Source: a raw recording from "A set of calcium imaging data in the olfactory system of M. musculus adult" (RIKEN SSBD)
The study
In vivo two-photon GCaMP imaging of the adult mouse olfactory system, from sensory neurons to mitral/tufted cells, comparing activity during nasal airflow and during odors at several dilutions.

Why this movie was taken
It is one trial of a concentration series that also includes a blank, other dilutions of 'Pna' and octylamine. Here the odor is 'Pna' (probably phenethylamine) 1:100, read from the file label. The mouse is tracheotomized, with artificial sniffing at one cycle per 0.6 s (inferred). GCaMP3 (brighter when calcium rises) is in mitral/tufted cells, inferred to be dendrites in glomeruli. Both panels show the same 509 x 24 µm strip, 0.66 µm per pixel. Top: gray fluorescence. Bottom: dF/F against the mean of 48-53 s; black no change, red to yellow to white increases, blue to cyan decreases. There are 207 frames, 0.106 s apart, each the mean of 3 scans, covering 48.0-69.8 s of a 73 s recording. Odor times were not recorded; onset near 55 s is inferred from sampled trials of the series. Blurring limits fine detail; motion and bleaching are uncorrected, and detector offset is not subtracted.

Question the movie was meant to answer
Does fluorescence along the strip change around odor presentation or with the sniff cycle, and if so where, when and in which direction?

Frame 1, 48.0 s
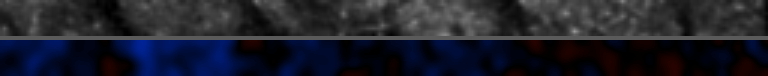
The strip crosses a row of what are probably olfactory bulb glomeruli, where mitral and tufted cells spread their apical dendritic tufts. In the mouse, each glomerulus collects axons from sensory neurons expressing one odorant receptor. These axons release glutamate onto the tufts, and local interneurons can inhibit both sides of that synapse. Excitation lets calcium into the dendrites and brightens GCaMP3, which follows with a lag and smooths fast changes. Speckled, dendrite-rich domains are separated by dark gaps, probably glomerular borders or vessels; I number the domains 1 to 6 from the left end, the last being a small one cut off by the edge.

Because the mouse breathes through a tracheotomy, the pump alone sets nasal airflow. In other work, airflow without odor drives activity in sensory neurons, partly by mechanosensation [PMC7378796], so sniffing clean air could produce rhythmic input here. The trial asks how probable phenethylamine at 1:100 alters that ongoing activity.

The dendrites are now in their pre-odor state. Domain 2 sits about 10% below its own 48–53 s mean, domains 1, 3 and 4 are weakly and patchily below, and domains 5 and 6 are near theirs. Domain 2 may be in the trough of a sniff-locked calcium cycle, but slow drift or tissue motion could look the same in one frame.

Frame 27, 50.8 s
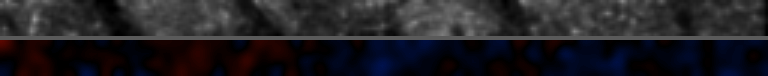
The tufts are cycling around their pre-odor baseline with every sniff. Since 48.0 s calcium has crested near 48.2, 48.8, 49.4, 50.0 and 50.5 s, about 0.6 s apart, which is the inferred sniff period. Domains 2 and 4 swing most, by up to about 10% to either side of their means, domains 1 and 3 swing roughly half as much, and domains 5 and 6 least. Domain 2 has just crested and is falling back through its mean at 50.8 s.

Five evenly spaced crests argue against slow drift and support sniff locking, although no sniff trace was recorded. Probably each airflow pulse drives sensory axons to release glutamate, calcium enters the tufts, and much of it is cleared before the next pulse. The unequal swings could reflect differing receptor sensitivity to airflow or local inhibition. The dendritic pattern holds its place sideways. Small movements in depth remain possible, but they would have to affect neighboring glomeruli very unequally.

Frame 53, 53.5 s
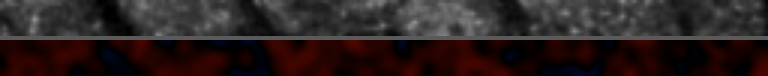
The tufts are still in airflow-driven cycling, with no sign yet of an odor response. Calcium crests near 51.2, 51.8, 52.3 and 53.0 s, with troughs midway between, and is rising again toward the next crest now. The 0.6 s spacing holds without a missed cycle, so the rhythm follows every sniff.

Domain 2 swings furthest, from about 9% above to 13% below its mean, with domain 4 close behind. Domains 1 and 3 swing about half as far, and domains 5 and 6 only a few percent. The low at 52.1 s is one ordinary trough in this series. The difference between glomeruli makes a uniform brightness change unlikely. Probably airflow-driven sensory input differs between glomeruli, with local inhibition perhaps deepening the troughs, but movement in depth could contribute. The current rise is no larger than earlier pre-odor peaks.

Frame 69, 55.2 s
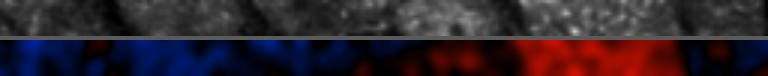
Domain 5 has switched from weak cycling to strong excitation, probably the first odor response. Its tufts follow the usual small crests at 53.6, 54.2 and 54.8 s and are at baseline at 55.1 s. By 55.2 s calcium is up about 20% across the whole domain, three times any pre-odor crest, and the GCaMP3 brightening is visible in the dendrites themselves. The rise stops at the dark gaps on either side, as expected if one glomerulus's receptor binds the odorant and its axons drive the tufts together. That confinement argues against movement. The timing fits the inferred onset near 55 s, allowing for GCaMP3 lag.

The small domain 6 beyond the far gap does not join in.

Domain 4 rises only patchily, while domains 1 to 3 sit below baseline. They passed their scheduled sniff trough at 55.1 s and are no deeper than in earlier cycles, so this needs no lateral inhibition.

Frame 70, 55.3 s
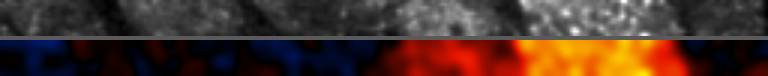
The odor response is growing steeply and has now recruited a second glomerulus. In domain 5, calcium in the tufts climbs within one 0.1 s frame from about 20% to 55% above baseline, and the individual dendrites brighten in place. GCaMP3 is slow, so a rise this steep probably reflects a strong, near-synchronous volley of sensory glutamate, with mitral and tufted cells firing in a burst.

Domain 4's patchy rise has become a domain-wide one of about 22%, twice its largest pre-odor crest, so it is probably responding to odor too. Its receptor may bind the odorant less tightly, giving weaker or later input. A sniff-locked rise adds to this, since domain 4 also cycled before odor.

Domains 1 to 3 recover from their trough, but domain 2 only reaches baseline just when its sniff crest is due, where it stood 5 to 11% above before. Domains 1 and 3 are also short of their usual crests. The rise is therefore probably already blunted, by inhibition or by weaker sensory input. Domain 6 stays near baseline, so the excitation remains glomerulus-selective.

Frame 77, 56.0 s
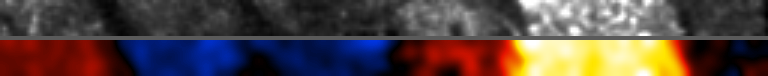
The odor response is now splitting the glomeruli, with some excited and others suppressed. Calcium in domain 5 climbs to about 90% above baseline by 55.5 s, sags slightly, then steps up to about 110% at 55.9 s. The two steps are about one sniff apart, so each probably reflects a fresh inhaled pulse of odor, with GCaMP3 and lingering calcium bridging the gap. Domain 4 peaks at 55.4 s, falls almost to baseline by 55.7 s and rebounds to only about half that peak at 55.9–56.0 s, which fits weaker, sniff-locked drive.

Domain 1 dips, then rises across its width to about 15% by 56.0 s, twice its largest pre-odor crest. It is therefore probably joining on the second odor sniff, although a smaller airflow component is included and a brief rise of similar size also occurs in the blank trial.

Domains 2 and 3 fall from 55.5 s and stay low while 1, 4 and 5 rise. Domain 2 still shows a small crest at 55.9 s, but 11% below baseline; domain 3 shows almost none. In the blank trial domain 3 rises instead, so this suppression depends on the odor. Interneurons driven by active glomeruli may be inhibiting these tufts or their sensory terminals, though reduced sensory input is also possible.

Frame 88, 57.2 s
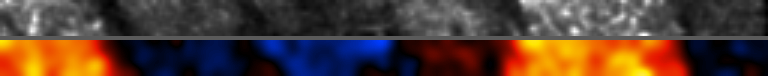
The odor response is shifting between glomeruli: domain 1 builds up while domain 5 fades. Calcium in domain 1 crests at 17, 40 and now above 50% near 56.1, 56.7 and 57.2 s, so each sniff adds calcium before the last has cleared. Its first rise beyond the pre-odor range came about 0.8 s after domain 5's, roughly one sniff later, and the strong one about 1.4 s later. Such growth favors a late odor response over airflow. Odorant accumulating in the mucosa may have reached the level a less sensitive receptor needs.

Domain 5 still crests with each sniff, but at about 110, 75 and 55% on three successive ones, so its calcium halves in two cycles. Receptor adaptation, synaptic depression or inhibition could explain this; odor removal fits poorly while domain 1 climbs. Domain 4 drops back to cycling around baseline, so its odor response was brief.

Domain 2 keeps a reduced rhythm on a lowered baseline, with troughs near −21 and −18% and crests still below zero. Domain 3 sits about 10% below baseline with its sniff rhythm almost gone, and domain 6 begins to sink below baseline too. Suppression lasting three sniffs is not an ordinary trough, though it does not prove inhibition.

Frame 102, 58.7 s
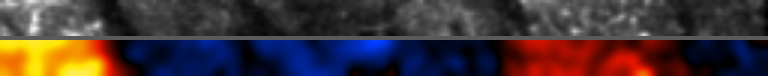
The two main odor-driven glomeruli have traded rank, and two others have lost their sniff rhythm. Domain 1's tufts now hold the most calcium. They crest near 57.3, 57.8 and 58.5 s at about 57, 83 and 89% above baseline and sag by 20 to 30 points between, so calcium from each sniff builds on the last. Domain 5 crests on the same sniffs at only about 55, 40 and 36%, and is back to 20% in the current trough. Its continued rhythm suggests odor still arrives but excites less, through receptor adaptation, synaptic depression or inhibition.

Domain 4 cycles around baseline at about its pre-odor amplitude. Domain 2's baseline climbs: its crests go from −5% to about +9% at 58.4 s, near their pre-odor height, although the rise is largest beside domain 1, where scattered light probably contributes. Its suppression is ending.

Domain 3 instead stays flat about 12% below baseline through every sniff, and domain 6 does the same more weakly. Because domains 2 and 4 keep cycling, the airflow itself has not stopped. Domain 3's tufts have lost their airflow-driven calcium swings, probably through strong inhibition or silenced sensory input, though GCaMP3 may miss small swings at low calcium.

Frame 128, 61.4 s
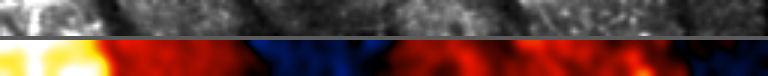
The odor-driven glomeruli have settled into a sustained, sniff-modulated state, and the latest sniff breaks it with larger rises. Domain 1's calcium crests near 93–110% on each sniff and falls to about 60–77% between, reaching a new high of at least 124% at 61.4 s, where the display begins to saturate. Domain 5 holds a plateau, with crests of 33–35% through 60.8 s, so its adaptation had levelled off. Its crest at 61.4 s is only about 21%.

Domain 2 recovers gradually: crests grow from about 8% at 59.0 s to 12, 17 and 22% on the last three sniffs. Domain 4 behaves differently, cycling unchanged around baseline through 61.1 s and then jumping to 19% at 61.4 s.

Domain 3 remains flat near −12%, without a sniff rhythm, until it lifts to −6% at 61.4 s; domain 6 stays slightly below baseline. Neighbors that swing by 15 to 20% across the same sniffs make tissue movement a poor explanation for the rhythm. Domains 3, 4 and 5 all leave their steady states on one sniff, about 6.1 s after the response began. That suggests a change in the stimulus, perhaps its end, because the other trials of the series, including the blank, also change about 6 s after their own onsets.

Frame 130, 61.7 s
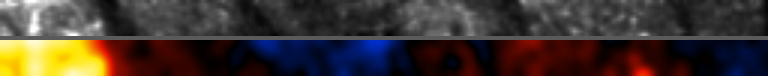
The tufts are in the falling phase of a sniff cycle, so calcium drops in all the active glomeruli together. Within about 0.2 s of the 61.4 s high, domain 2 falls from about 22 to 5% and domain 4 from 19 to about 2%, with small patches below. Probably the sensory volley has ended and the dendrites are clearing calcium. Both troughs stay at or above baseline, where domain 2's dipped to about −3% and domain 4's to −9% one sniff earlier, so the lift in both glomeruli outlasts the peak.

Domain 1 loses about a quarter of its signal but remains at about 90%, which fits calcium carried over between sniffs. Domain 5 weakens to about 8%, its lowest level since its response began. The signal is strongest at one small spot, perhaps a single strongly active process.

Domain 3 slips back to about −9%, still higher than the −13% of its suppressed plateau, and domain 6 is little changed just below baseline. A fall this fast recurs on every sniff, and GCaMP3 decays within about a quarter of a second in some other cells [PMC4630588], so movement is not needed to explain it.

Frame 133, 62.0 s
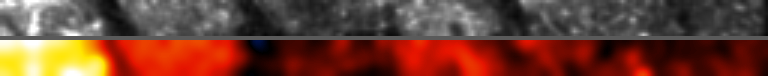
The next sniff re-excites domains 2 and 4 beyond anything earlier while domain 3's suppression lifts. Domain 2's tufts stay just above baseline through 61.8 s, then calcium jumps to 25% at 61.9 s and 35% by 62.0 s. Domain 4 rises with it to 28%, about the height of its first odor response. This high comes 0.6 s after the one at 61.4 s, on the next sniff.

Domain 3 goes from −9% to about 11% within three frames, its first rise above baseline since suppression began, and domain 6 climbs to 10%, twice its largest pre-odor crest. The two glomeruli that had lost their sniff rhythm thus switch on together. Relaxed inhibition or rebound is likely.

The formerly excited glomeruli go the other way: domain 1's crest is lower than at 61.4 s, and domain 5's falls to about 14%. This opposite turn argues against uniform brightening or movement, and odor has probably just ended. In other mouse bulb recordings, glomeruli suppressed during odor become active after it stops, and excited ones become suppressed [PMC13066794]. Since the offset was not recorded, that remains an inference.

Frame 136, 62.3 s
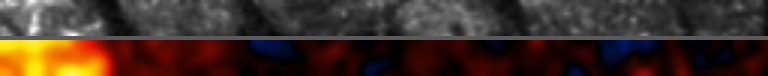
The tufts enter another sniff trough, and the odor-driven calcium is falling away. From 62.1 s calcium drops in every domain. By 62.3 s domain 2 is at about 9% and domain 4 at about 5%, both slightly above their 61.7 s troughs, one 0.6 s sniff earlier. That repeat supports sniff-locked sensory volleys with calcium clearance between them.

Domain 3 falls only to just above baseline, with patches below, instead of going under, so its suppression has eased through a whole cycle. Domain 6 also stays slightly above baseline.

Domain 5, the first responder, is down to about 2%, with a patch below baseline, so little of its odor response remains.

Domain 1 stays strongly elevated, but drops from 104 to about 63%, well below its 81% trough one sniff earlier. Falling calcium in both odor-excited glomeruli, together with release of the suppressed ones, fits odor having ended within the last sniffs better than adaptation confined to one receptor. Residual odor in the mucosa and slow clearance could keep domain 1 high.

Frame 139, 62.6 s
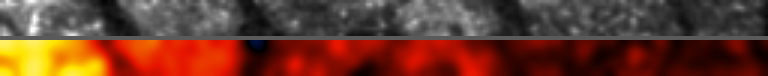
The next sniff re-excites the tufts, but domain 1's share of it is shrinking. Calcium rises in domains 2, 3, 4 and 6 from 62.4 s. Domain 2 climbs furthest, to about 35%, and domain 4 crests at 23% at 62.5 s. They start together, so domain 2's larger rise reflects a stronger response and not an earlier one. This high follows those at 61.4 and 62.0 s by one sniff each.

Domain 3 reaches about 18%, far above any pre-odor crest, and domain 6 about 9%. Suppressed glomeruli are therefore not just recovering but overshooting, which fits rebound excitation or lost inhibition on top of airflow drive.

Domain 5 crests at only about 9%, little more than before odor, so its response is nearly spent. Domain 1 brightens again, to about 73%, yet its crests have gone from 124 to 104 to 73% on three successive sniffs. Its drive is weakening, as expected if odor delivery has stopped and remaining odorant is clearing.

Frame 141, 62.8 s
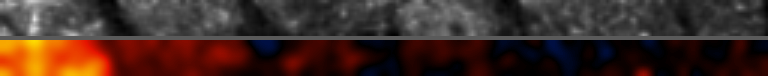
The sniff-driven volley has passed, and calcium falls across the tufts for the third sniff in a row. Domain 2 drops steadily over 0.2 s from its 62.6 s high of about 35% to 13%. Domains 3 and 4 sink to about 5%, with small below-baseline patches. Domain 3 again avoids a dip below baseline, so its release from suppression still holds.

Domain 1 remains by far the most active, but falls from 73 to about 50%. That is already lower than its previous trough, so less calcium is carried over between sniffs. Domain 5 is at baseline on average, with several patches below it, which fits an exhausted odor response.

One small process at domain 5's edge still holds more calcium than the tufts around it. It stood out in the same place at 59.6 and 61.7 s, and the surrounding pattern has shifted sideways by only a fraction of a pixel. It is therefore better read as a locally active process than as one moving into view. Movement in depth cannot be excluded, but is not needed to explain a fall that repeats with every sniff.

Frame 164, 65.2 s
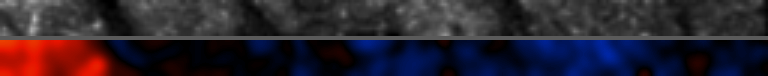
The tufts keep following the sniffs while their elevated calcium drains away. Domain 1's crests decline from about 65% at 63.2 s through 56 and 61% to 48% at 65.0 s, and its troughs from about 42 to 25%. Domain 2's crests shrink from about 29 to 20%, domain 4's from 22 to 13% and domain 3's from 16 to 9%, as their troughs return to baseline or below. Domains 2 to 4 are therefore sliding from the post-suppression overshoot back toward airflow-driven cycling, while domain 1's odor response decays over seconds. Waning residual odor, slow calcium clearance or returning inhibition could set that pace.

Domain 5 still rises and falls by several percent with each sniff, close to its small pre-odor swing, but the whole cycle has moved down. Its crests go from about 5% at 63.8 s to −3% at 65.0 s, and its trough is about 10% below baseline at 65.2 s. The first responder has thus passed from excitation to an undershoot. This is probably suppression or depressed sensory input: the same glomerulus also undershoots after its weaker excitation in the blank trial, while domain 6 beside it stays near baseline, which argues against bleaching alone.

The 65.2 s low is a sniff trough shared by all domains.

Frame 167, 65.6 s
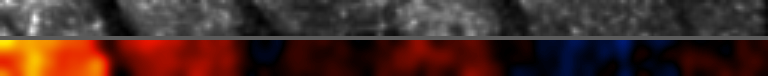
The next sniff re-excites every glomerulus in proportion to its drive. The trough lasts through 65.4 s. Within one frame, calcium then jumps across domains 1, 2 and 4, and by 65.6 s domain 1 has climbed from about 27 to 48%, domain 2 from 1 to 19% and domain 4 from −3 to 12%. This high falls two sniffs after the one at 64.4 s, so the rhythm still holds about ten seconds after the response began. A fresh volley of sensory glutamate probably drives it. Domain 1's crest equals its previous one, so the deeper low at 65.2 s did not mean its drive had failed.

Domain 3 swings weakly above baseline along with domain 4, which supports reading its last dip as a shared trough.

Domain 5 also rises, by about 7 points from −10 to −3%, close to its pre-odor swing, but it starts so low that it crests below baseline through much of its middle. Its sensory volley therefore still gets through, on a lowered calcium baseline. That looks more like a tonic undershoot after strong excitation than a lost response to airflow. Local inhibition or reduced resting input could hold it down, with bleaching a possible minor part.

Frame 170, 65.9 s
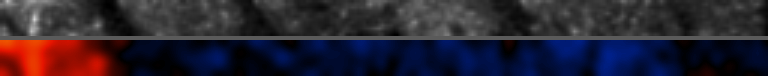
The sniff-driven volley ends and the tufts lose calcium across the whole strip, with domain 2 now crossing below its baseline. Its GCaMP3 signal falls frame by frame from about 19% at 65.6 s to 4% at 65.8 s, then to about −4%. Domains 3 and 4 go below slightly earlier, by 65.8 s, probably because their peaks were smaller. This low comes about one sniff after the one at 65.2 s. Domain 2 sits lower in it, but its pre-odor troughs went to −10% or beyond, so it is returning toward its airflow cycle and not becoming suppressed. Domains 3 and 4 are likewise within their pre-odor trough range.

Domain 1 drops to about 26% but remains the only glomerulus still holding substantial calcium between sniffs. Its response is weakening but is not over.

Domain 5 sinks to about −10%, deeper and more evenly than at its last crest, so it keeps its sniff rhythm within the undershoot. It is the only glomerulus whose trough goes clearly below its pre-odor range, which singles it out from the shared low.

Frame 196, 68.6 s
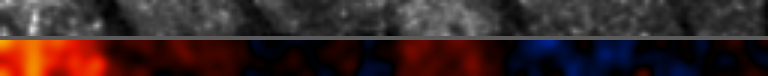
Domain 1's response is becoming more phasic: its tufts empty further between sniffs, yet each volley still refills them. On successive sniffs its troughs sink from about 25 to 21, 17, 13 and 11%, while its crests only ease from about 42 to 33% and then reach 37% at 68.6 s. The swing on each sniff is still about twice its pre-odor size, some 13 s after the response began. Sniff-driven input therefore remains enhanced while the tonic calcium drains. Residual odorant released with each airflow pulse could do this, as could a lasting gain in response to airflow itself.

Domains 2 and 4 swing around baseline with about their pre-odor amplitude, cresting near 10–16 and 7–14% and dipping to about −4 to −8 and −6 to −11%. Domain 2's strong late peaks have faded, so both are back to airflow-driven cycling. Domain 3's small swings around baseline have also returned.

Domain 5 keeps a weak sniff rhythm, but its crests stay about 3 to 6% below baseline, so its undershoot persists. Because the other glomeruli have returned to their own baselines, bleaching cannot account for most of it.

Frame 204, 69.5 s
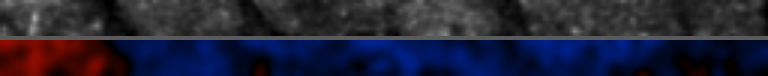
Two more sniff cycles pass, and domain 1's tufts keep a modest reserve of calcium between volleys. Calcium falls from about 37% at 68.6 s to 18% near 69.0 s, recovers to about 32% at 69.2 s and drops to 12% by 69.5 s. The highs are one 0.6 s sniff apart, so airflow still paces the tufts. The latest trough is deeper than the one before it, but about the same as that at 68.3 s, so the emptying between sniffs has nearly levelled off and the troughs now vary from cycle to cycle. Domain 1 remains above its pre-odor level even at its lowest.

Domains 2 and 4 crest near 9 and 7% at 69.2 s, then fall to about −9 and −10%, with domain 3 also dipping. These are ordinary pre-odor-sized swings, so this broad low reflects the airflow cycle and needs neither inhibition nor bleaching. Movement in depth can add a little, but such falls recur at every sniff.

Domain 5 crests at about −3% and drops back to −9%, so it follows the same sniffs on a baseline that stays depressed.

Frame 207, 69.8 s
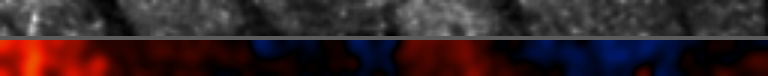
The next sniff begins to refill domain 1's tufts, so this odor-activated glomerulus is still elevated when the movie ends, nearly 15 s after the response began. Calcium starts to rise after 69.6 s, jumps by 69.7 s and edges up to about 25% by 69.8 s, most strongly along the bright process. This falls one 0.6 s sniff after the crest at 69.2 s, although it is smaller so far and may not have peaked. The deep trough between them therefore reflected lost carryover, not failed sensory drive.

Domains 2 and 4 rise to about 7 and 11% at 69.7 s and then level off, domain 4 slightly higher; the order of these two varies between sniffs. Their swings match pre-odor airflow cycling. Domain 3 only reaches about baseline, with patches below.

Domain 5, the first responder, rises a few points with the same sniff but stays about 5% below baseline, while domains 4 and, weakly, 6 crest above theirs. It thus ends with its sniff rhythm weakly present and its resting calcium still lowered. Lasting inhibition or depressed input could hold it there, although bleaching may contribute a little.

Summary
The strip probably crosses six glomeruli, where receptor-specific sensory axons excite mitral and tufted dendrites and local interneurons can restrain both. GCaMP3 reports dendritic calcium, with a lag.

Before odor (48–55.1 s), calcium cycled with every 0.6 s sniff, most in domains 2 and 4 (about 10% either way), probably because pumped airflow drives their sensory axons. From 55.2 s domain 5 rose steeply to about 110% by 55.9 s, then faded to a plateau near 35%. Domain 4 responded for about two sniffs and returned to its airflow cycle. Domain 1 joined about 0.8 s after domain 5, climbed sniff by sniff, overtook it by 57.3 s and peaked above 120% at 61.4 s. Domain 2 sank below baseline but kept its rhythm and recovered from about 58 s. Domain 3 fell about 12% and lost its sniff rhythm until 61.3 s; domain 6 did so more weakly.

From 61.3–62 s the pattern reversed: domains 2, 3, 4 and 6 overshot, domain 1 began to decay and domain 5 collapsed toward a lasting undershoot of about 7%. By 66–69 s domains 2, 3, 4 and 6 were back to airflow cycling, while domain 1 was still elevated.

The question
Mostly answered. Fluorescence changes at the inferred onset, with clear location and direction: up in domain 5 (55.2 s), 4 (55.3 s, briefly) and 1 (from 56.0 s); down in 2 and 3 (from 55.5 s) and, weakly, 6. A second transition at 61.3–62.0 s is probably odor offset: the blank and three other odor trials examined also change about 6 s after their own onsets, even when onset comes later.

Sniff coupling is strong: all six domains share a period near 0.6 s before odor. No sniff trace gives the phase, and odor timing was not recorded.

The blank trial is not flat. Domains 3 to 6 rise in it from about 56 to 62 s (domain 5 by up to 34%) and domain 1 briefly, perhaps from residual odor or a flow change. What it lacks is domain 1's large sustained rise, domain 5's steep early rise and the suppression of domains 2, 3 and 6, so these are the best candidates for odor effects. Each condition was seen once, and trial order could matter.

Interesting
1. Domain 3 loses its airflow rhythm during odor while its neighbors keep theirs. Strong inhibition, silenced sensory input, or calcium too low for GCaMP3 to report swings could explain this. I am confident of the loss, unsure of the cause. It is partial at 1:900 and nearly absent at 1:8100, so it grows with concentration. Imaging sensory axons and blocking GABA-B receptors would separate input from bulb inhibition.

2. Domain 5's response fades faster, and domain 4's is briefer, at 1:100 than at 1:900 or 1:8100, while domain 1 responds most at 1:100. In other work, sensitive mitral/tufted glomeruli often respond less at high concentration, attributed to inhibition from other glomeruli [PMC11908152]. Receptor adaptation is an alternative. I am moderately sure of the trend, from single trials; repeats in random order would test it.

3. After the probable offset, suppressed glomeruli overshoot and domain 5 undershoots. This resembles the inverted post-odor activity reported in mouse bulb glomeruli [PMC13066794]. Rebound, released inhibition or depressed input could produce it. Bleaching is unlikely to explain most of domain 5's undershoot, because neighbors return to baseline. A recorded odor trace and silenced interneurons would distinguish these.

